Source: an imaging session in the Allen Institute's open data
# Still stripes in mouse visual cortex: activity that holds, jumps and leaves a negative

A picture that stops moving might be expected to fade from the visual cortex. In this running mouse it did not. Motionless stripes kept selected neurons of the primary visual cortex (V1) active for more than a minute. When the stripes were vertical, that activity leapt from one set of cells to another about six times a minute, although nothing changed on the screen. When a pattern was replaced, the cells carried a faint negative of it, for 15 seconds or more after horizontal stripes.

The simplest reading is that V1 keeps a live map of where light and dark fall on the retina, and that each sideways eye movement redraws it. The eyes were not tracked in the data available, so that explanation is an inference. The holding, the jumps and the negative are measurements, all from one session in one mouse.

## The circuit and the task

V1 receives the retinal image through the thalamus. Many of its neurons prefer edges of one orientation. Some also care about phase, meaning exactly where the light and dark stripes fall. Brief or drifting stimuli say little about how these cells treat a scene that stays put. An early stage of the Allen Institute's change-detection training happens to ask that question.

A head-fixed, four-month-old female mouse ran on a disc and watched a still grating for an hour. The grating switched 281 times between vertical and horizontal (taking the logged angles in their usual sense), with no blank between. A lick within a second of a switch earned water, and 21 switches brought water for free. Licking too early postponed the switch, so a grating typically stayed for 9 seconds but sometimes for as many as 72.

Each orientation came in two versions, here called A and B. They differed by a half-turn rotation, which keeps the orientation and can only shift the stripes. Judging by the cells' responses, it swapped light and dark. Five minutes of grey screen came before and after the task, and a repeated film ended the session. The mouse ran for 85% of the task.

The calcium indicator jGCaMP8s was confined to cell bodies and expressed across neuron types, so excitatory and inhibitory cells are mixed. The recording covers 4,006 neurons in eight planes, 39 to 320 µm deep, under a patch of cortex 400 µm wide. Each was sampled 9.5 times a second, and there was almost no sign of cells appearing in two planes. Activity is given as the percentage rise in fluorescence over a cell's baseline.

## 1. A quarter of the cells hold a still image without fading

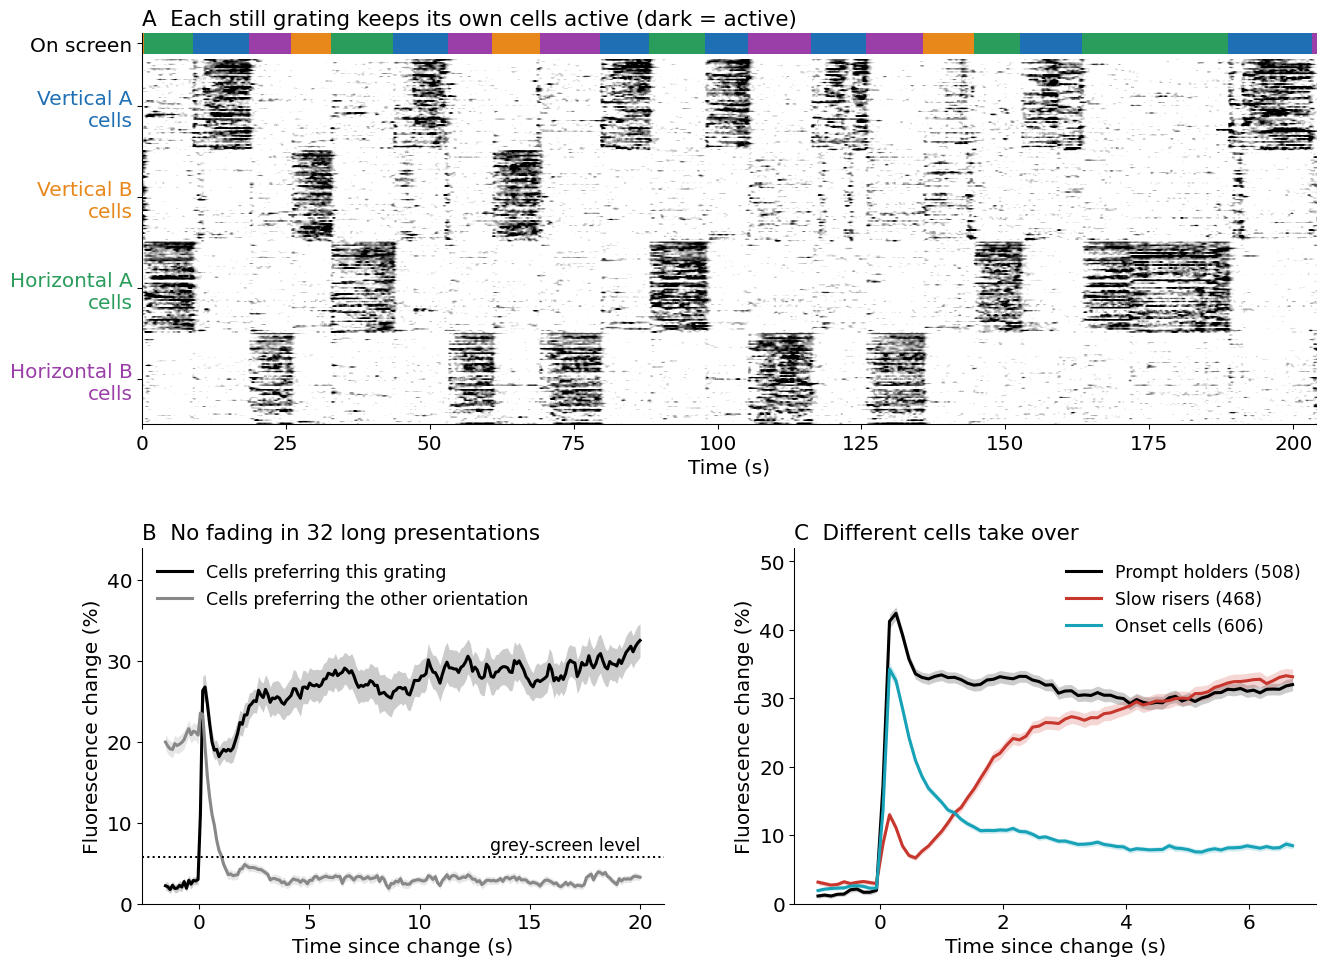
Each grating had its own set of cells; panel A shows the 60 most selective for each. In all, 976 neurons (24%) were "holders". Four to seven seconds after their preferred grating appeared, they stood at least ten points above their level both on grey and on the other orientation. On presentations not used to pick them, they averaged 31% for the preferred grating, 6% on grey and 3% for the other orientation. Some preference, usually weaker, was detectable in 90% of all cells.

The holders did not tire. Across 32 presentations longer than 20 seconds, they averaged 27% at 4–7 seconds and 29% at 15–20 seconds (panel B). Most of these began with a reward, which lowers activity for a while, but the ten that did not were just as steady. In the five longest, which lasted 59 to 72 seconds, holders still averaged 20–40% over the last ten seconds. Only about 6% of cells held any one grating, and the rest on average fell slightly. The mean of the whole population therefore barely moved, rising from 4.8% on grey to 6.2%.

Holders reported where the stripes were, as well as their orientation. Of the 603 that preferred a horizontal grating, 91% gave less than half their response to the other horizontal version. This is how classical simple cells behave, with separate zones for light and dark. Among vertical holders the figure was 63%, probably because the jumps described below blur the two versions.

Holders occurred at every depth but were commoner in the deeper planes. They made up 9% of the few cells at 39 µm, 13–20% at 79–201 µm, about 40% at 240–279 µm and 29% at 320 µm.

The likely source is steady thalamic drive, amplified by the running state. That would fit their abundance towards the middle layers, where most thalamic fibres end. Small tremors of the eye during running may also keep refreshing the image. A resting mouse might show more fading.

## 2. The image passes from fast cells to slow ones

A switch set off a brief population burst that reached all depths almost together. Planes imaged at the same instant differed by 25 ms or less, in no consistent order. Cells at 240 µm led those at 121 µm by about 15 ms, but cells at 279 µm trailed those at 79 µm by about 20 ms, and the deepest and shallowest planes were level.

The cells then parted ways (panel C above). Some 606 onset cells peaked at 34% and sank to 8% by six seconds. About half of the holders responded promptly and stayed up. The other 468 were slow risers. They were at only 8% half a second after the switch, reached half their final level at 1.6 seconds, and stood at 33% by six seconds. Of these, 88% met the same definition on separate presentations. The groups are parts of a continuum.

A sluggish indicator cannot explain the rise, because the same cells fell by half within about 0.3 seconds when their grating left. Nor can the mouse's habit of braking at a switch. The cells climbed to about 33% whether it hardly slowed or nearly stopped.

The grating-specific pattern of the first 0.3 seconds correlated only 0.38 with the pattern at six seconds. The handover was nonetheless partial: a readout built on the late pattern still named the grating from the first burst on 93% of held-out trials.

Other work with drifting gratings found that about as many V1 pyramidal cells gain strength as lose it during a stimulus, depending on their input from parvalbumin and somatostatin interneurons (Heintz and colleagues, 2022). A plausible mechanism here is that the burst recruits inhibition, whose gradual decline releases the slow risers.

## 3. Under vertical stripes, activity jumps around a ring

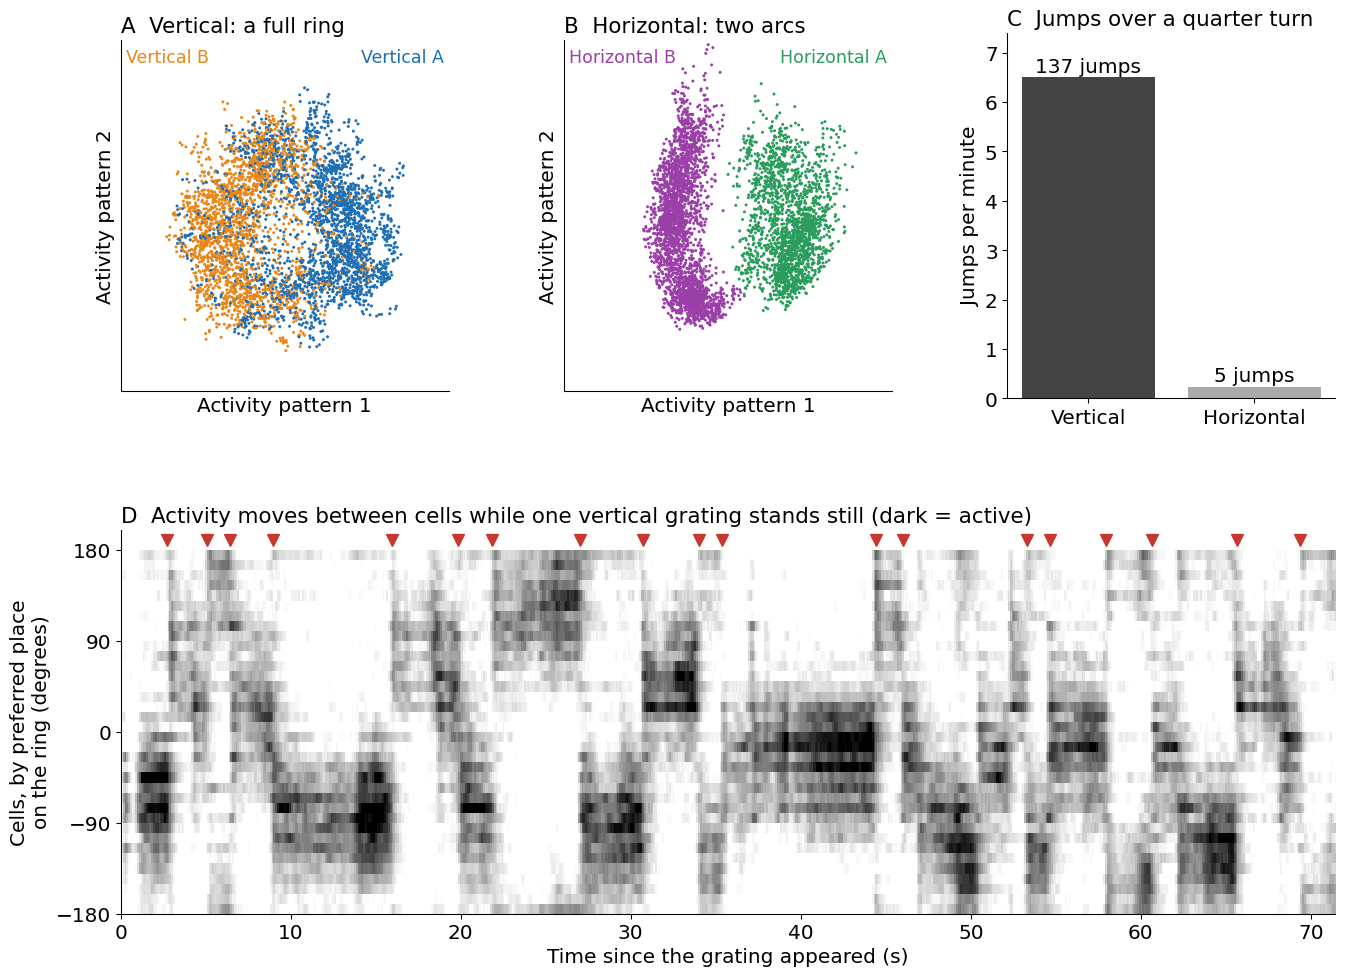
Two vertical gratings should give two patterns of activity. They gave a continuous ring of patterns (panel A, where each dot is one moment, placed by the two strongest patterns in the population). The two versions favoured opposite sides, 176° apart on average, yet either could put the cortex anywhere on the ring. Horizontal gratings kept to two nearly separate arcs (panel B).

About a third of all neurons (1,268) had a strong, reproducible preference for one place on the ring, and each was active over roughly a third of it. Neighbouring cells were barely more alike in this than distant ones. The whole depth of tissue moved together. The upper four and lower four planes, read separately, agreed on the position to a median of 8°, against about 80° when mismatched in time.

Activity dwelt in one place, drifted, and then leapt within about 0.3 seconds. Panel D shows the longest presentation, an unusually busy one, with jumps marked in red. Away from the switches, jumps of more than a quarter turn occurred 137 times in 21 minutes of vertical stripes and 5 times in 22 minutes of horizontal stripes (panel C). The population looked more like the wrong version of the grating for 21% of the time under vertical stripes and 4% under horizontal ones. It signalled the wrong orientation less than 0.1% of the time.

Brain movement is an unlikely cause. The same patterns fluctuated four to six times less under horizontal stripes or grey, although the mouse ran about as much. The signal also belonged to the cell bodies, since the surrounding tissue carried less than a tenth as much.

Eye movements would explain it. Head-fixed mice make 97% of their saccades (rapid eye movements) roughly horizontally, with a mean size near 7° (King and colleagues, 2023). A sideways saccade carries vertical stripes across a cell's receptive field, but slides horizontal stripes along themselves. Phase repeats with every stripe, so shifting it traces a ring.

One further test gave mixed support. If gaze is the cause, an offset on the ring might survive an intervening horizontal grating. It did weakly when the same vertical version returned (correlation 0.2–0.3), but not when the other one did (0.07). Switching generated inside the cortex is therefore not excluded, though it would not readily explain why one orientation is spared.

## 4. A departed grating leaves its negative

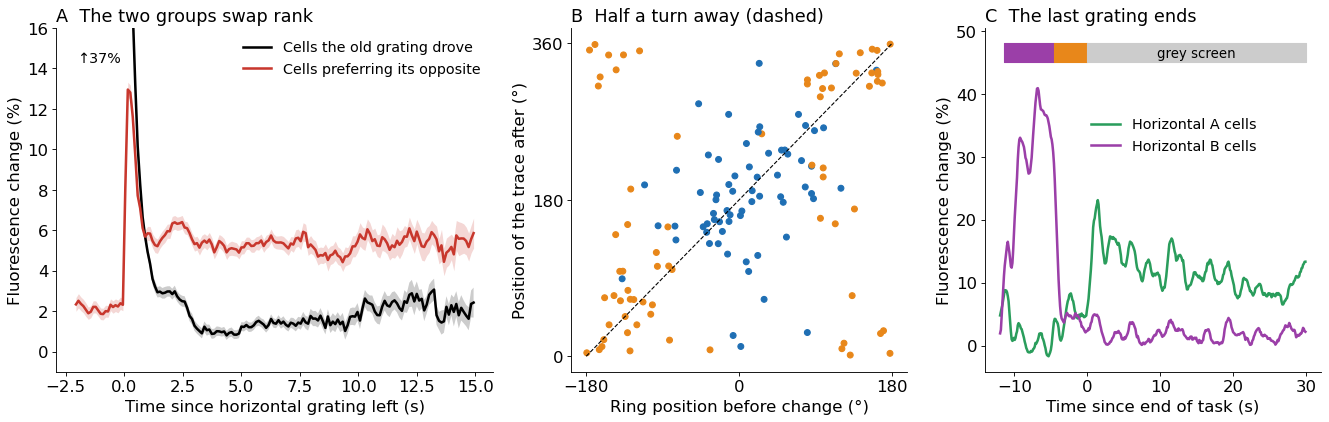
While a horizontal grating was on, its phase-selective holders averaged 37%, and cells preferring the opposite version averaged 2%. About a second after it gave way to vertical stripes, the two groups swapped rank (panel A). At 4–7 seconds the formerly driven cells were at 1.3% and their opposites at 5.3%. The reversed difference was about 12% of the original, and it had this sign in 80% of 551 cells.

The trace was faint but dependable. Four to five seconds after a horizontal grating had gone, the population identified which version it had been on 99% of held-out trials. The reversal was clear at 10–15 seconds and weaker at 15–20. It was undetectable in the seven presentations that allowed a later look. It was also present in uncorrected fluorescence.

Vertical gratings left a weaker negative, which lay on average 175° around the ring from where activity had just been (panel B; version A in blue, B in orange). Even among presentations of an identical grating, the negative followed the place the cortex had actually occupied (correlation 0.44; no shuffle exceeded 0.23). Whatever adapts thus follows the jumps.

Fatigue of the driven cells is probably only part of the story. The opposite cells, which had been quiet, became more active after longer exposures: 6.6% after more than 15 seconds, against 5.0% after less than 9. On average they did not exceed their grey-screen level while the new grating was on, so release from inhibition could suffice.

The task ended only once, but that moment is suggestive (panel C). On the blank screen, cells preferring the opposite of the last horizontal grating (purple bar) rose to 16%, against their usual 7%. The final vertical grating (orange bar), shown for just 4.5 seconds, produced no such rise.

This resembles a negative afterimage. A likely origin is local adaptation in the retina or thalamus, which would make formerly dark stripes signal as brighter, though adaptation within the cortex could do the same. Whether the mouse saw anything is unknown.

## 5. The cortex and the legs register changes that the tongue misses

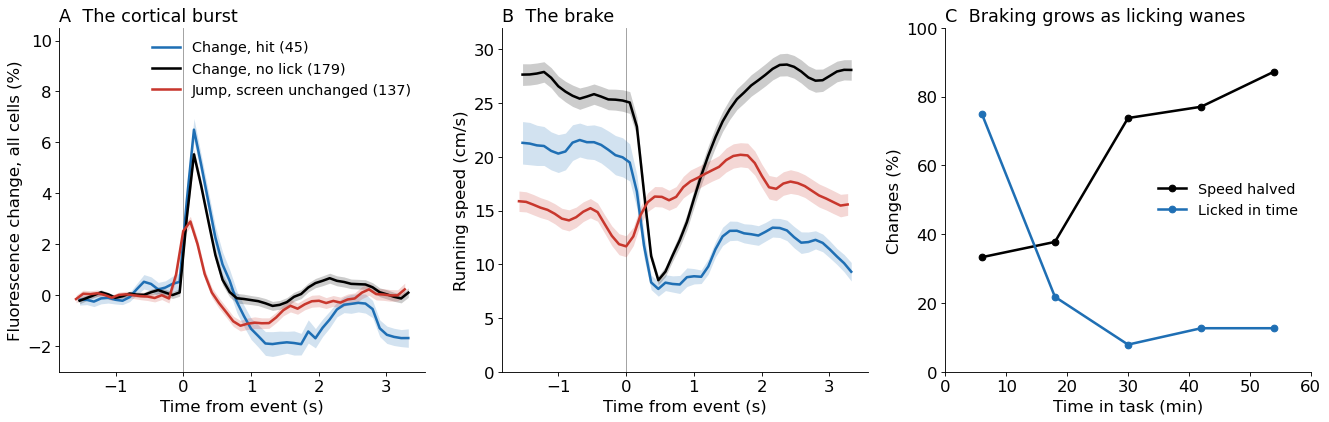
By its licks, the mouse was a beginner. It answered 45 of 260 scored changes in time (17%), where its spontaneous licking would have caught about 10%, and it licked at 1 of 28 sham changes. Its running told a different story. When it was moving at a switch, it began to brake after about 0.15 seconds and slowed on average from 27 to 10 cm/s. Successful licks came much later, at a median of 0.7 seconds. Speed was at least halved on 70% of changes that drew no lick, on 69% of hits, and on only 11% of sham changes.

V1 responded about equally either way. The population burst over the first 0.3 seconds averaged 4.8% on hits and 4.3% on misses, a difference within chance. Neither the burst pattern nor the activity just before it predicted a hit, though hits were few and some were luck. Most misses therefore seem to arise beyond V1, in linking a detected event to licking, or in motivation.

Braking grew during the hour, from 36% of changes in the first 23 minutes to 78% afterwards, when the mouse also ran faster (panel C). At matched running speeds it still rose, from 34% to 65%. The cortical burst did not grow with it (4.6% early, 4.3% late). Hits meanwhile fell, though the early ones were inflated by frequent licking. Sudden light is known to arrest running through the superior colliculus (see Visser and colleagues, 2024). The growth here might be a learned pause for water, or a change of state that unmasks that reflex.

The jumps on the ring also came with a population burst, about half the size of that at a real switch (panel A). Yet the mouse braked after only about a fifth of them, no more often than at random moments. The contrast with real switches is modest, because jumps came mostly at low speeds and often early in the hour. Under those conditions only about a third of real switches drew a brake.

A slight slowing instead preceded the jumps (panel B), as if they were part of the animal's own movement. In other work, a signal from the pulvinar lets V1 distinguish saccades from motion in the world (Miura and Scanziani, 2022). Such a signal could be at work here, or the jumps may simply be weaker events.

## 6. The held image weakens when the mouse drinks

Between two and six seconds after a rewarded switch, the holders averaged 22%, against 34% when the mouse did not lick. Across the whole population, 31% of cells were reliably less active during drinking and 15% more active.

Part of this is probably the loss of the well-known boost that locomotion gives to V1. The mouse moved at 8 cm/s while drinking and 28 cm/s otherwise. The cells that dropped tended to be those that followed running on the grey screen (correlation 0.49). Even without licking, holders averaged 28% at low speeds and 36% at high speeds. But slowing predicts less than half of the drop: at drinking speeds with no licking, holders still averaged about 30%. The remainder could come from licking, reward or a change in arousal, which this task does not separate.

State may also alter which cells are active. Both horizontal patterns lay 60–80° further along their arcs during the first, lick-heavy quarter hour than later. Later rewards pushed one of them back by 85°, but did not reliably move the other. A small vertical shift of the eye during drinking is one guess.

## 7. Cells that share a place on the ring are faintly linked without stripes

On the grey screen before the task, cells with nearby places on the ring fluctuated together slightly more than cells with opposite places. Their correlations were 0.029 and 0.007. With running and population-wide fluctuations discounted, near pairs stayed positive (0.010) and opposite pairs turned negative (−0.009), well beyond shuffled pairings. Only cells more than 30 µm apart were compared, so mixing of light between neighbours is unlikely.

The values after the task were somewhat larger (0.015 and −0.013), a difference too uncertain to credit to the gratings. Most of the bias thus predated this hour, though earlier experience may have shaped it. The structure was weak. The ring's two patterns held about 0.6% of the remaining grey-screen variance, some 13 times chance. Shared thalamic inputs, or connections between cells with matching receptive fields, would produce such a bias. The cortex itself showed no sign of sustaining the full ring without a stimulus.

The slow risers were not specialists for still images, either. The closing film drove reproducible responses in 93% of them and in 89% of all cells.

## What remains open

In this mouse, V1 reported three things on different time scales: that the image had changed, where its stripes now lay, and, in negative, where they had lain before. All three were present while the animal was still poor at the task. One session cannot show whether training alters them, and without pupil measurements arousal cannot be separated from running. The eye-movement account makes a direct prediction: each jump on the ring should coincide with a horizontal saccade, and the angle jumped should follow the saccade's size.

